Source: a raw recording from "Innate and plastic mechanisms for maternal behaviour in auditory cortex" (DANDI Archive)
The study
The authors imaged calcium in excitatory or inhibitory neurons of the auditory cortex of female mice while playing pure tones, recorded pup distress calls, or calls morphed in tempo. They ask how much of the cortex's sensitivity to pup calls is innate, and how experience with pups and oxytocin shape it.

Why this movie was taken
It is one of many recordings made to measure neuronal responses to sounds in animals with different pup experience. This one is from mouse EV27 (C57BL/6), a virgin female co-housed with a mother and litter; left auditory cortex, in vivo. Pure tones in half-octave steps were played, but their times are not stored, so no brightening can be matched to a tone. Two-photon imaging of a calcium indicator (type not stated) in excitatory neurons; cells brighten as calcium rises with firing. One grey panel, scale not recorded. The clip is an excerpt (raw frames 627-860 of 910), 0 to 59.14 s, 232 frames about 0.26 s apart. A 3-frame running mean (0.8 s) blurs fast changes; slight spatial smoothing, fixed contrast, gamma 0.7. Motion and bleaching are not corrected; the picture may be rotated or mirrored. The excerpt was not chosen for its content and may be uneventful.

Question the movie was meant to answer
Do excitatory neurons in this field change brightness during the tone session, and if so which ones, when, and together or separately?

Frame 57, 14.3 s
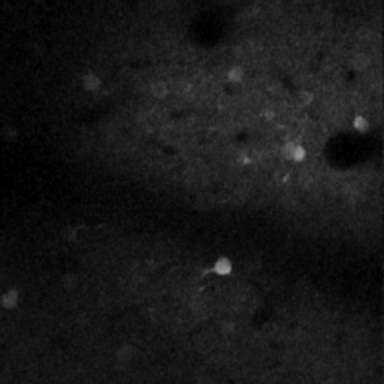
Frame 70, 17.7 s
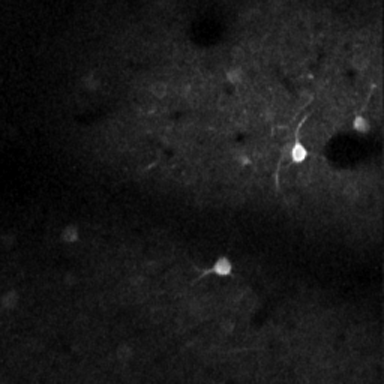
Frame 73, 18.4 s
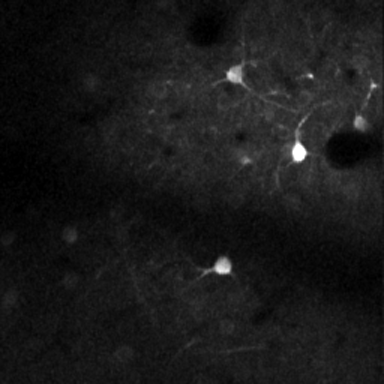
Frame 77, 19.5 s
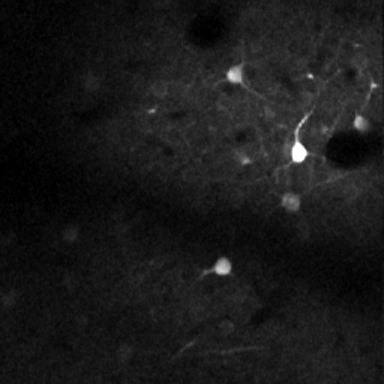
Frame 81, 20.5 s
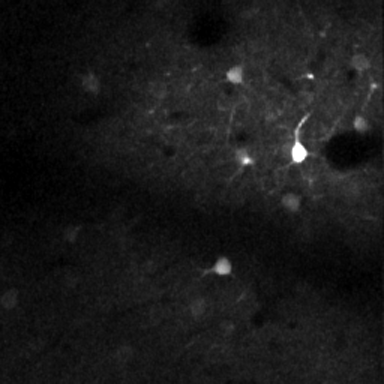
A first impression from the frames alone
The orphan descending dendrite may be one stretch of a longer neurite that crosses the bright pair. Seen: when the descending dendrite brightens (clearest at 17.7, 28.7, 41.0 and 47.1 s, again at 57.3 s), an oblique fibre on the opposite side of the pair often shows too, leading toward the pale soma above. At 41.0 s this happens while the brightest neuron is near its dimmest, so the fibre is hard to explain as that cell's own dendrite. The soma touching the brightest neuron does not follow. Inference: both stretches may belong to one neurite passing over or under the pair, owned by the pale upper soma or by a cell out of plane. The notes treated only the lower stretch and assigned it no owner.

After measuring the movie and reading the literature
Scattered fibre pieces flash together as one neuron
A fibre beside the brightest nerve cell and a slanting fibre across from it flash together in all five clear events of one recording, along with three other nearby fragments and no visible cell body, so they are most likely branches of one neuron lying mostly out of view.

What cannot be shown comes first. There is no depth stack and there are no tone times, so no result here proves that two fibre pieces belong to one cell. The one test of physical continuity through the bright pair came out negative: nothing in the gap exceeds chance (p=0.25).

What is seen is clear. The descending dendrite beside the brightest neuron and the oblique fibre on the other side of the pair light together. All five clear peaks of each are matched by the other. Their traces correlate at 0.78, and at 0.81-0.82 once the bright neuron, its apical dendrite and neuropil are removed, against a shifted-trace maximum of 0.26. The link survives in both halves, without any one event, without registration, and with every third frame only, so the 3-frame averaging did not create it. Spatial smoothing of 0.6 px cannot join pieces tens of pixels apart. The excerpt was not chosen for content, but it is short.

The measurement also changes the picture. Three other fragments belong to the set: a vertical piece and two spots, within about 80 pixels, with pairwise r of 0.71-0.83. They match 5, 3 and 5 of the five events, and the vertical piece has two further peaks where the descending dendrite shows only small bumps. This looks like an arbour cut by the imaging plane.

Ownership is inferred. The bright neuron falls or stays flat in three clear events; the touching soma and the pale ring-like soma, the reader's candidate, show no consistent step. Of 73 soma-sized blobs, none steps up at all six tested events. The soma test is weak, however, because it failed to link some dendrites with their presumed cell bodies. The best reading is one neuron with its soma out of plane, about 85%. That the two stretches form one continuous process is about 40%: it would have to curve, because the oblique fibre's straight extension misses by 14 pixels.

Two recordings of another field in the same mouse each show one interrupted fibre, the same in both, that co-flashes across its gap. That supports the general kind, in one mouse only.

The biology is ordinary. Sibling dendrites of one pyramidal neuron share calcium transients (mean r=0.92 in PMC6974354), and disconnected pieces of one neuron in a plane are a recognised analysis problem (PMC12121936). Only this particular set is new. The record does not mention it; the source paper could not be opened. The practical point is that these five pieces should not be counted as five neurons.

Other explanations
Different neurons driven by the same tones: 6%. Against: three of the four partners match 5 of 5 events, and no soma joins. Cannot be tested without tone times.

Pale ring-like soma as owner (reader's candidate): 4%. Partial r 0.11; steps at six events -1, -3, -4, 7, 19, 2; own peaks near 45 and 55 s when the stretches are quiet. The fibre does point at it, and its ring may be crossed by other fibres.

Touching soma: 3%. Partial r 0.07, no step after halo removal; noisy ROI beside a saturating cell.

Brightest neuron: 1-2%. Partial r 0.02; falls or flat at 3 of 6 tested events, and falls at a fourth (57.3 s). It does rise at 17.7 and 47.6 s.

Motion, neuropil, halo or averaging artefact: under 1%.

Axon rather than dendrite, within the main explanation: roughly 10-15%, untested. The descending stretch decays more slowly than the four thin pieces (0.57 versus 0.07-0.27 of peak at the same averaged time point), which fits a thicker dendrite but does not prove it.

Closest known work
Nearest: PMC6974354 (passages read). In awake mouse V1, apical tuft branches of one layer 5 neuron in a single plane correlate at a mean of 0.92; an example branch of another neuron gives 0.13; branch-specific events are under 3%. Same: disjoint in-plane branches flash together. Differs: parent reconstructed there, unseen here; auditory cortex here.

PMC12121936 (passages read): axons and dendritic branches come in and out of the field, so one neuron appears as disconnected, far-apart ROIs; groups them by correlation. Same phenomenon and kind of test.

PMC6821494 (passages read): most dendritic transients in motor cortex pyramidal cells coincide with cell-wide events; arbours traced there.

Left as new: only the identification of this particular five-piece set in this recording; no new principle.

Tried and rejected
Against or unhelpful: (1) gap continuity p=0.25 over the box; the earlier z 2.2-2.7 patch was picked by eye, and the gap ROI gave r=-0.19, dominated by the pair's halo. (2) Soma-ownership power is limited: plain traces link dendrites to their presumed somata at only 0.07-0.29; on rises the 360,122 cell and the bright cell gave 0.10 and 0.15, while c235 gave 0.83 at a site chosen as the maximum. (3) In the 73-blob scan three blobs had nominal p of 0.011-0.028, about what 73 tests give, with 4 of 6 positive steps each. (4) c235 passed a median step test (p=0.039) but falls at two of six events. (5) Hand-placed same-cell benchmark on c235 dendrites failed (0.44, -0.12, -0.19), perhaps misplaced ROIs, so there is no internal same-cell reference. (6) Spot (245,130) matches 3 of 5 events; the vertical piece has two extra peaks. (7) Right-hand fibre (r=0.57) left as uncertain; lower-right fibre dropped (r=0.28, -0.07 without one event). (8) The 0.45 map threshold is below the shifted-map maxima (median 0.48, top 0.67), so it is not itself a significance cut. (9) Field-wide automatic groups in rec_15980522 were not counted. (10) The first trace script failed on empty background masks.

